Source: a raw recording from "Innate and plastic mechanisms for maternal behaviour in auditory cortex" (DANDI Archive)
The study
The authors imaged calcium in excitatory or inhibitory neurons of the auditory cortex of female mice while playing pure tones, recorded pup distress calls and calls morphed to be faster or slower. They ask how much of the cortex's sensitivity to pup calls is innate, and how experience with pups and oxytocin shape it.

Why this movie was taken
It is one of many recordings made to measure how cortical neurons respond to sounds. Here trains of 32 kHz tones were played at several repetition rates; the session name appears to list 2, 5, 10, 12 and 20 Hz. Sound times are not stored, so no change can be tied to a particular sound. The mouse is a C57BL/6 female, imaged in vivo; her experience with pups is not described. The single grey panel shows a calcium indicator (type not recorded) in excitatory neurons; a cell brightens as calcium rises with firing. Frames are about 0.26 s apart, for 59 s; the clip is raw frames 1241-1474 of 1620. Each frame is a running mean of 3 (0.8 s), lightly smoothed, with fixed contrast (gamma 0.7), so brief events are blurred in time. Motion and bleaching are not corrected. Scale and depth are not given; the picture may be rotated or mirrored.

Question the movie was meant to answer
Do excitatory neurons in this field change in calcium while the tone trains are played, and if so which cells, when and by how much?

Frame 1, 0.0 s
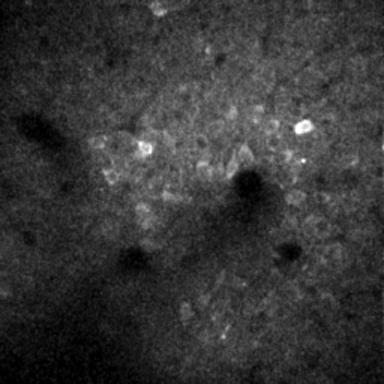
This is a patch of auditory cortex in a living mouse, where excitatory neurons, most of them presumably pyramidal cells, carry a calcium indicator. When such a cell spikes, voltage-gated channels let calcium in, the indicator brightens, and pumps and buffers then bring it down over hundreds of milliseconds or longer. Thalamic and local cortical inputs drive these cells, while inhibitory neurons, unlabelled here, limit how long and how often they fire. In awake rats, most primary auditory cortex neurons lock to slow click trains, with a median limit of 32 Hz, and at very fast rates answer mainly at onset (PMC3655960). The 32 kHz trains, apparently at 2 to 20 Hz, probe such rate tuning, which bears on how cells read call tempo.

At this moment most neurons look quiet, their dim somata barely rising above the neuropil, the haze of labelled dendrites and axons. Several are rings around darker centres, as expected when the indicator stays out of the nucleus. The dark round and elongated gaps are probably blood vessels, the largest bordered by tapered, pyramidal-looking somata. Two cells, one on either side of that vessel, are far brighter and still ring-like. They could be firing, or simply hold more indicator or resting calcium; one frame cannot separate these.

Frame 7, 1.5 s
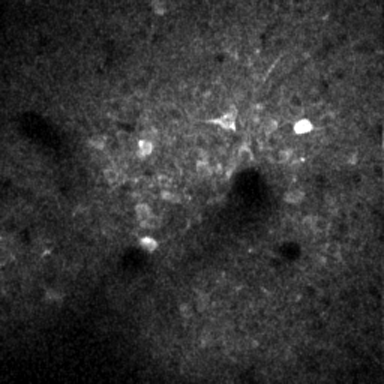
Two patterns of firing overlap. A group on the far-left side of the field has just been driven together: the left-hand of the two bright cells, two ring-shaped cells beyond it, a cell at the upper edge and the neuropil around the elongated vessel all gain signal to about 0.3 to 0.8 s and then dim together, the neuropil from nearly 30% above its later level. So joint a peak fits one shared input followed by calcium clearance.

Other neurons start separately. A cell beside the lower vessel is barely visible at first, starts to brighten by about 0.5 s and peaks near 1.3 s, with a thin process lighting up beside it. Only around 1.3 s does a second neuron near the large vessel emerge from the neuropil, its triangular soma and tapering dendrites fitting a pyramidal cell. Spikes travelling back into the dendrites probably opened calcium channels there too. The bright cell on the far side of that vessel gains signal until its ring fills in, so it is probably active as well. Most other cells stay dim, so somatic activity is sparse. Tone-driven and spontaneous input both remain possible, and a slight focus shift may contribute to the fine processes.

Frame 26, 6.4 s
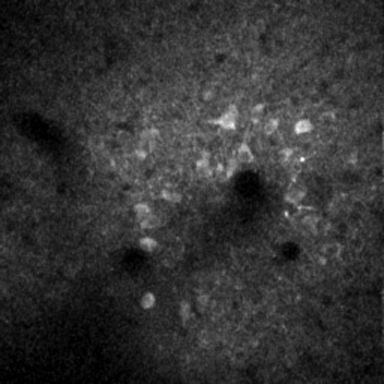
Activity is passing from one small set of excitatory neurons to another. The cell beside the lower vessel fades from about 1.5 s to 4 s, as expected when firing stops and calcium is pumped out, then brightens modestly again to about 5.4 s. The left-hand of the two initially bright cells loses most of its signal by 3 s and settles by about 5 s, so its brightness was mostly calcium rather than extra indicator. Its partner across the large vessel stays bright until about 5 s and then regains a ring-like look. The triangular pyramidal cell does not simply decay: it dips near 3.6 s, climbs to its highest signal so far at 4.6 s with its side process lit, and then declines, so renewed spiking keeps its calcium up.

Meanwhile, a neuron below the lower vessel is faint at 3.1 s, strong by 4.1 s and stays lit. Beaded fine processes beside the large vessel brighten over the same interval and persist, perhaps neurites of an active cell outside this plane. Brief blurring around 3.1 s means a focus shift could also have revealed them. Whether tones drove any of this remains unknown.

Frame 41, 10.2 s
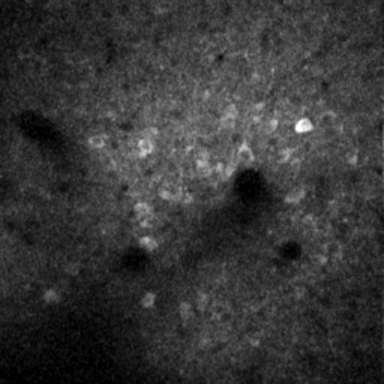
The active set turns over again, and two nearby excitatory neurons move in opposite directions. The triangular pyramidal cell recovers to about 7.5 s, then sinks and is well down by 9.7 s. This fall after several renewed rises suggests that its spiking was sustained and then stopped, rather than that the indicator was merely slow. Its neighbour across the large vessel, ring-like until 8.2 s, fills in by 9.0 s and stays the brightest cell, so it has probably fired again. A small tissue shift near 8.2 s may exaggerate its preceding dip, but not the lasting rise.

The beaded neurites beside that vessel fade through about 9 s, while other fine processes near the pyramidal cell light up from 7.7 s and are nearly gone by 10.2 s. Local calcium transients or focus changes could explain both. The neuron below the lower vessel dims, and a faint cell farther out appears by 9.0 s. At 10.2 s the left-hand neuron and the ring-shaped cell beyond it stand out again, while the neuropil around the elongated vessel rises by nearly 30%. This is the same group that peaked together near 0.3 to 0.8 s, so it probably shares an input that the triangular cell and its partner do not follow.

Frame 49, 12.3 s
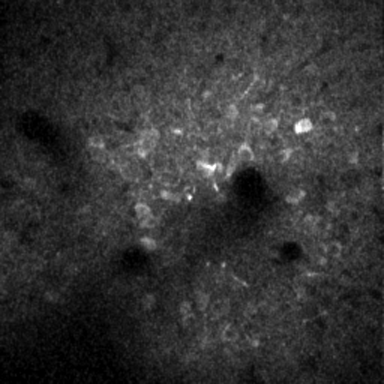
The shared rise on the left side ends, and calcium then climbs mainly in fine neurites. The left-hand neuron and the cell at the upper edge peak near 10.5 s and decline by about 12 s as the neuropil around the elongated vessel dims too; so joint a fall fits calcium clearance after a common input. The cell beside the lower vessel brightens separately, to about 11.0 s, and fades.

Beside the large vessel, a single punctum appears at 10.5 s, is intense from 11.0 to 11.5 s and weakens by 12.3 s. Because it lights up alone, it probably reports a local calcium rise in a bouton or a dendrite crossing the plane. Short branched processes between it and the vessel follow at 12.0 s and are much brighter by 12.3 s, as if an active cell outside the plane had fired. Thin, partly beaded segments also emerge far apart, above and below the vessel. Faint rings sharpen on the other side at about the same time, so a focus shift probably reveals some of these structures; it need not mean that a shared input drove them together. The brightest neuron keeps a high signal, whereas the two somata below the lower vessel fade.

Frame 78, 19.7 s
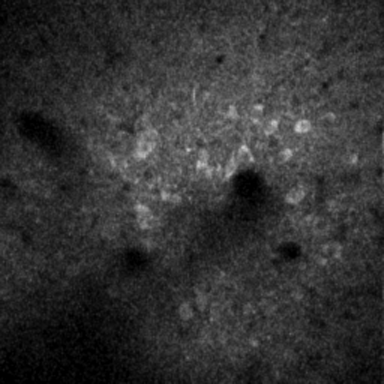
The population settles toward quiet: calcium falls in the cells that were active, and no soma replaces them with a comparably strong rise until the end. The branched processes beside the large vessel stay bright to 13.6 s, then fade to a dim, patchy cluster by 15.9 s, as if their parent cell had stopped firing. The brightest neuron also declines by 15.9 s, partly recovers around 17.2 to 18.4 s, and is ring-like again at 19.7 s, so it probably fired a little more before calcium was cleared. The cell beside the lower vessel sinks into the neuropil.

The isolated punctum brightens again near 14.3 to 14.8 s while the nearby branches dim, which supports a separate bouton or dendrite. Several scattered neurite segments are brightest at about 16.6 s and gone by 18.4 s. Two of them, on the side of the pyramidal cell, also lit together near 8.7 s, which suggests repeated firing of one axon or of linked neurites. A small tissue shift occurs at the same moment and may add to their brightness, but most somata keep their outlines. By 19.7 s the left-hand neuron is just beginning to rise again.

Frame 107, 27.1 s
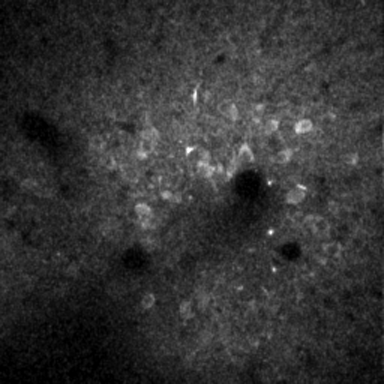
The lull ends with another joint response on the left side of the field. The left-hand neuron, the same cell that was bright at the start, is only moderately bright at 19.7 s, filled in by 20.2 s, ring-like by 22.3 s and mostly faded by 23.6 s, as after a spike burst followed by calcium clearance. It does not act alone: the neuropil around the elongated vessel rises by about a third at 20.5 s, a ring-shaped cell beyond it brightens, and cells near the upper edge rise weakly. The same group peaked near 0.5 and 10.4 s, so the interval is again about 10 s, as a regularly repeated input would give. Tone trains could supply it.

The branched processes beside the large vessel flare again at 23.6 s and fade by 25.9 s, supporting repeated firing of a parent cell. A punctum below them starts to brighten first and outlasts the flare, so it probably belongs to a different neurite.

By 27.1 s, separate puncta and short segments light up, while most somata keep their outlines. Three puncta lie roughly in line beside and below the large vessel; the lower two also brightened together at 24.8 s. Those two could be boutons of one axon that fired twice, although small focus shifts remain possible.

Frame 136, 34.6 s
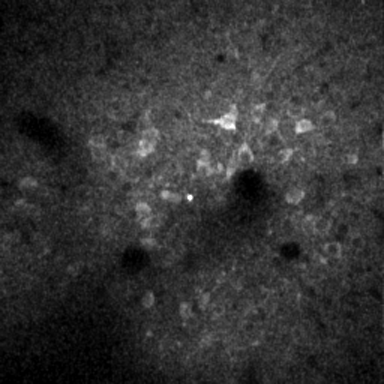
Firing returns to the somata. The neuron below the lower vessel brightens first, from about 27 s to a peak near 28.9 s, and clears by about 32 s. Then the left-hand neuron is dim at 29.7 s, a bright ring at 30.7 s, intense and filled in at 32.0 s, and mostly faded by 34.6 s, as after a spike burst followed by calcium clearance; display saturation probably hides its nucleus at the peak. The neuropil around the elongated vessel rises with it, by about a fifth at 31 s, and so do the ring-shaped cell beyond it and two cells toward the upper edge. This is the fourth joint rise of this group, again about 10 s after the last. The tissue is steady, so a focus shift does not explain it; a repeated common input, possibly the tone trains, does so better.

As this group fades, the triangular neuron rises from 33.3 s and is strong by 34.6 s, with a tapered process lit beside its soma; its place and shape match the pyramidal cell active earlier. It rises outside the shared event, so its input is probably separate. The aligned puncta fade by about 29 s, whereas the isolated punctum left of the vessel lights up again by 33.3 s and persists, probably a bouton or dendrite.

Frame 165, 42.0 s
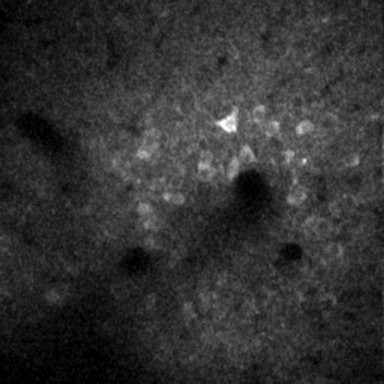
The triangular pyramidal neuron goes through a full cycle: it stops firing, clears its calcium and then fires again. Its soma and side process are already dimmer at 35.8 s, weak by 37.1 s and near their quiet level at 40 s, apart from a small rise at 38.4 to 38.7 s. It is clearly brighter by 41.2 s and intense at 42.0 s. A fall over a few seconds supports the idea that its long plateau needed continued spiking. Near 41.0 s the left-side group also rises once more, weakly: the neuropil around the elongated vessel by about 13%, with the upper-edge cell and a trace in the left-hand neuron. The pyramidal cell's earlier bursts did not follow that roughly 10 s rhythm, so their near coincidence here may be chance.

Away from the pyramidal cell, the neuron below the lower vessel and a faint cell farther out brighten near 36 to 37 s. The isolated punctum is lost by about 38.4 s. Another punctum and a thin segment beyond the pyramidal cell flare at 35.8 s, as they did together several times before, during a tissue shift that may add to their brightness. A long straight process beside the large vessel lights at 40.2 to 40.5 s. Several lower somata blur at 42.0 s, so a focus shift occurs, but the pyramidal cell had begun to rise before it.

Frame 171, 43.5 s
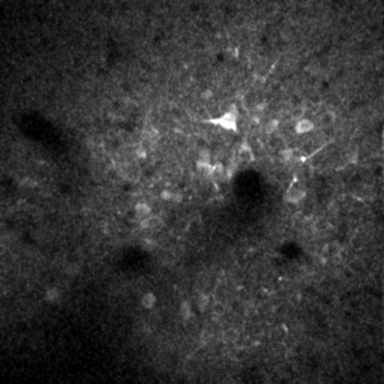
The triangular pyramidal neuron probably fires a second burst soon after the first: its soma dims until about 42.5 to 42.8 s, then climbs to become intense and filled in by 43.5 s. Its side process lengthens and brightens with it, as expected if spikes invade the dendrite and open calcium channels there. The dip comes as the tissue returns from the shift at 42.0 s, so focus may exaggerate it; the later climb is stronger than the first.

Fine neurites join in. Branched processes left of the large vessel brighten from 42.8 s, and a short segment below them follows. Across the vessel, a punctum visible at 42.0 s regains signal and by 43.3 s proves to sit on a straight process, so it is probably a swelling on a neurite rather than an isolated structure. Beaded segments above and puncta far below also appear by 43.5 s, and the neuron below the lower vessel begins to brighten again, probably with new calcium entry.

A smaller focus shift contributes: the tapered soma at the vessel edge changes outline and a ring beside the triangular cell vanishes. The near-simultaneous neurites therefore do not establish a shared input.

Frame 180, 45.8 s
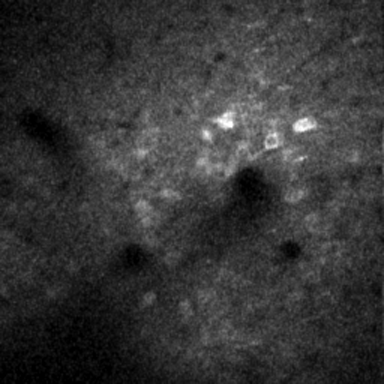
The triangular pyramidal neuron keeps its calcium high through 45.1 s, with its side process still lit, so spiking or slow clearance sustains the plateau. Most fine neurites do not hold their signal: the beaded segments above and the branched processes left of the large vessel fade by about 44.3 s, as brief axonal or dendritic transients would. The punctum on the straight process stays bright until 45.1 s. The neuron below the lower vessel peaks near 44.0 s and fades.

From 45.3 s the tissue moves sideways and probably in depth. A ring-shaped soma with a thin process, not seen at 45.1 s, appears between the two brightest cells and sharpens by 45.6 s, while the tapered soma at the vessel edge, the straight process and the lower somata blur or vanish. The ring is therefore more likely a cell entering the plane than one that has just fired. A compact bright body beside the triangular cell appears at the same time and has the same ambiguity. The triangular cell's smaller outline need not mean calcium clearance. Its neighbour across the vessel brightens and nearly fills in by 45.8 s; it had begun to brighten slightly before the shift, so it may be firing again, though the shift could contribute.

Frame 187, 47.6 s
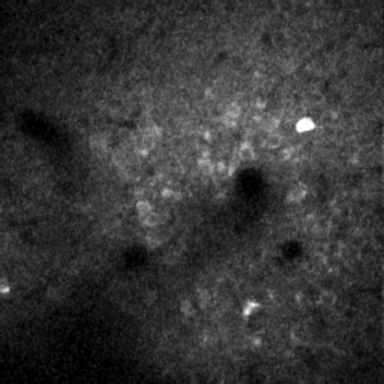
The two brightest neurons now move in opposite directions. The triangular pyramidal cell dims steadily and is a faint patch by 47.1 s, while its partner across the large vessel keeps gaining signal, its ring closing until the soma is almost uniformly bright at 47.6 s. The partner has therefore probably fired again, with display saturation helping to hide its nucleus.

The tissue seems to move part of the way back: the tapered soma at the vessel edge sharpens from 46.3 s, but the field stays displaced sideways. The newly seen ring fades to a faint outline, which fits a cell that crossed the plane. The compact body beside the triangular cell peaks near 46.1 s and fades smoothly, which could be focus or calcium clearance. The triangular cell was bright before the shift, so its dimming now probably means that spiking stopped and calcium was cleared, although an incomplete return could exaggerate it.

New activity starts elsewhere. A structure at the far left edge lights up by 47.1 s, and a short, bent process well below the large vessel appears at 47.4 s and intensifies, probably a dendrite or part of a soma. Their staggered onsets suggest separate inputs.

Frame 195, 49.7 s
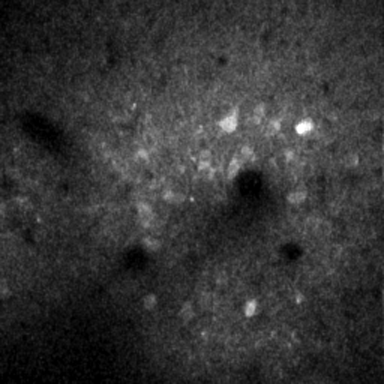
The triangular pyramidal neuron begins to regain calcium while its partner across the large vessel starts to lose it. The triangular soma and its side process re-emerge at 48.4 s, while the tapered soma at the vessel edge still keeps its outline, so this modest early rise probably reflects renewed spiking. The stronger rise by 49.4 to 49.7 s is less certain: the side process vanishes, the tapered soma changes shape and several puncta and lower somata appear, all pointing to another depth shift. The partner stays saturated to 48.9 s and then dims unevenly, through calcium clearance, that shift, or both.

Elsewhere, the left-edge structure fades by 48.4 s, just as a soma beside the lower left vessel brightens; that soma is dimmer again by 49.7 s, as after a brief burst. The bent process below the large vessel extends a thin tail at 48.4 s, then gives way to a compact oval, so it was probably the edge and dendrite of one active neuron whose soma has now moved into the plane.

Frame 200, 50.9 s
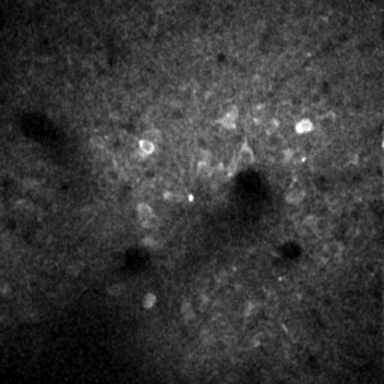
The left-side group begins another joint response. The left-hand excitatory neuron, the cell that burst near 0.8, 20 and 32 s, appears as a faint ring beside a dim neighbour by 50.4 s, then brightens sharply by 50.9 s while that neighbour stays dim. Its dark centre remains visible, as the indicator is kept out of the nucleus. The neuropil around the elongated vessel, the ring-shaped cell beyond it and the cells toward the upper edge start to rise with it, about 10 s after their weak rise near 41 s. The tissue has returned from its shift near 49.9 s before this starts, so calcium entry driven by a common input explains it better than focus.

Elsewhere timing differs. The neuron below the lower vessel also brightens, from about 49.7 to 50.9 s. The triangular pyramidal neuron loses signal from about 50.2 s, and the oval soma below the large vessel fades. Since the tapered vessel-edge soma sharpens into a thin-walled wedge with a process at its tip, defocus may add to calcium clearance. The partner cell stays bright. The isolated punctum left of the vessel intensifies by 50.2 s and persists, probably a bouton or dendrite with its own calcium rise, though focus could contribute.

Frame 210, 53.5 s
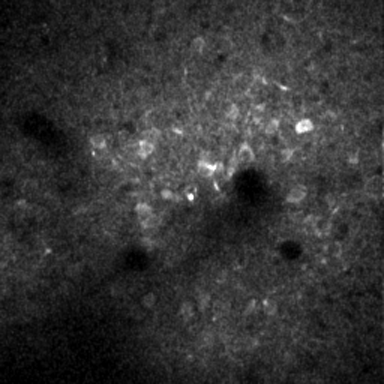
The joint response peaks and clears, and activity moves back into neurites. The left-hand neuron is brightest near 51.7 s and fades to a mottled patch by 53.5 s. The neuropil around the elongated vessel peaks at about 51.5 s, a third above its quiet level. The upper-edge cell peaks near 52.1 s, and another neuron far above the large vessel emerges as a ring by 51.5 s, fills in by 52.2 s and is faint by 53.5 s. These rises overlap, and the same cells also rose together near 32 s, so the slightly later peaks probably reflect later or longer firing within a shared response, not a separate event. The triangular pyramidal neuron sinks into the neuropil at the same time, while its partner stays bright, so the input does not reach all cells alike.

A thin, broken process above these cells lights up from 52.2 s and persists. The branched processes left of the large vessel flare only between 53.0 and 53.5 s, with the short segment below them. Their return at the same site again supports repeated firing of a parent cell. The tapered vessel-edge soma loses its tip process around 52.2 s and becomes more rounded, so a depth shift probably reveals some neurites.

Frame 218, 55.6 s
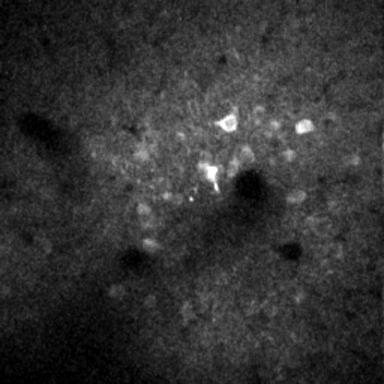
The triangular pyramidal neuron fires again after its silence: its soma is faint through 54.5 s, emerges with its side process at 54.8 s and is intense by 55.3 s. The tapered soma at the vessel edge still keeps its wedge shape at 54.8 s, so the rise probably begins with calcium entry. By 55.3 s that wedge has become rounder and blurred, so a depth shift may add to the triangular cell's brightness. Its partner stays bright throughout.

The same shift probably reveals more of the cell left of the large vessel. Its branched processes give way to a compact, soma-like body, now continuous with the short segment below. That segment is therefore probably a dendrite of this cell rather than a separate neurite, and the unseen parent may lie just outside the usual plane. Its strong signal fits continued firing, but focus could explain much of the increase.

The broken process above fades by 54.8 s, and the isolated punctum dims by 55.3 s, through calcium clearance, defocus or both.

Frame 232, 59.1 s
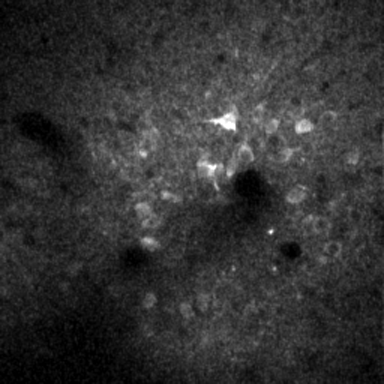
The triangular pyramidal neuron probably fires again, twice, as the clip ends. Its soma dims at 56.1 s, just as the vessel-edge soma regains its wedge, so that drop is partly a return in depth. From 56.8 s, however, it brightens to about 57.9 s while that wedge stays clear, dips during a small shift, and by 59.1 s is intense with a longer side process, which fits new calcium entry. Its partner loses about a third of its signal, and the soma beside the lower left vessel peaks near 57.6 s.

The cell left of the large vessel shrinks back to a branched bright core within a paler body, so part of its signal at 55.6 s owed to focus; the core stays well above its quiet level, so calcium is still raised. A punctum below the vessel and another beyond it brighten together at 56.3 s, fade smoothly, and return together near 59 s. The fading starts before the shift near 58 s, and the same two paired before, so they fit boutons of one axon firing twice, with focus perhaps deepening the gap.

Across the clip, some cells fire repeatedly on their own timing, while the left-side group rises together about every 10 s. So regular a rhythm suggests the tone trains, but without sound times it cannot prove them.

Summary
In this patch of auditory cortex, spikes open calcium channels in excitatory neurons; the indicator brightens, then fades as calcium is pumped out. Two kinds of activity overlap. On the left side, one neuron, a ring-shaped cell beyond it, cells toward the upper edge and the neuropil around the elongated vessel rose together near 0.3, 10.2, 20.5, 31, 41 and 51.5 s, about every 10.2 s. Some cells joined weakly or not at all in a given cycle. Other neurons fired at irregular times. A triangular pyramidal neuron held calcium, with several renewed rises, from 1.3 to about 8 s, stayed quiet until 33 s, then rose near 34, 42, 44, 50, 55, 58 and 59 s. Its partner across the large vessel was bright early, dimmed to a ring by about 40 s and filled in again by 47.6 s. Cells beside and below the lower vessel had bursts of their own. Fine neurites flared repeatedly at the same sites. The tissue shifted briefly many times, most strongly near 45 to 50 s, so some structures came and went without a calcium change.

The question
The movie answers this partly. Excitatory neurons do change calcium. The best candidates for tone responses are the left-side group, because their joint rises recur at a fixed interval and do not depend on the tissue shifts. In another recording of the same field, during pure tones, the same cells and neuropil rose on a different spacing, at multiples of about 5.1 s, while the triangular cell and its partner did not keep to it. Two other mice given the same trains showed no 10.2 s rhythm. A rhythm that changes with the sound set fits sound-driven input, and argues against a slow intrinsic rhythm such as the roughly 0.1 Hz oscillation of vessels (PMC12715225, in rats). Without sound times this stays an inference, and no rise can be assigned to a repetition rate. The neuropil rose by 13 to 34%; the upper-edge cell reached about five times its quiet brightness, and the left-hand and triangular neurons at least three times, lower limits because both saturate. The triangular cell's change is not focus: it is dim near 28 s and strong at 34.6 s in equally sharp frames. Most somata change little.

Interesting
1. Responses of the left-side group vary: the neuropil rose most near 20.5 s and least near 41 s, and the left-hand neuron was strong in four cycles and weak at 10.2 and 41 s. This could be tuning to repetition rate, or ordinary variation between repeats. The recurrence is close to certain, the reason for the variation unknown. Sorting all trials of the full recording by rate would test it.

2. Neighbouring neurons in one field follow different inputs: the triangular cell and its partner ignore the 10 s rhythm. Local mixing of tuning is known in mouse auditory cortex (PMC7269667), but these cells might instead follow arousal or spontaneous network activity. The difference in timing is clear, its cause is not. Recording silent periods and pupil size would separate these.

3. The branched processes left of the large vessel flared near 13, 24, 43 and 54 to 59 s. They were dim in many equally sharp frames between, and rose fast and fell slowly, so calcium, not focus alone, drives them; focus probably added to the peak at 55.3 s. Two neurites on the side of the triangular cell flared together at least seven times, five of them close to a tissue shift, but also at 30.2 s without one. Movement-linked firing is a possible, speculative reading. Recording running alongside a calcium-independent marker would test it.

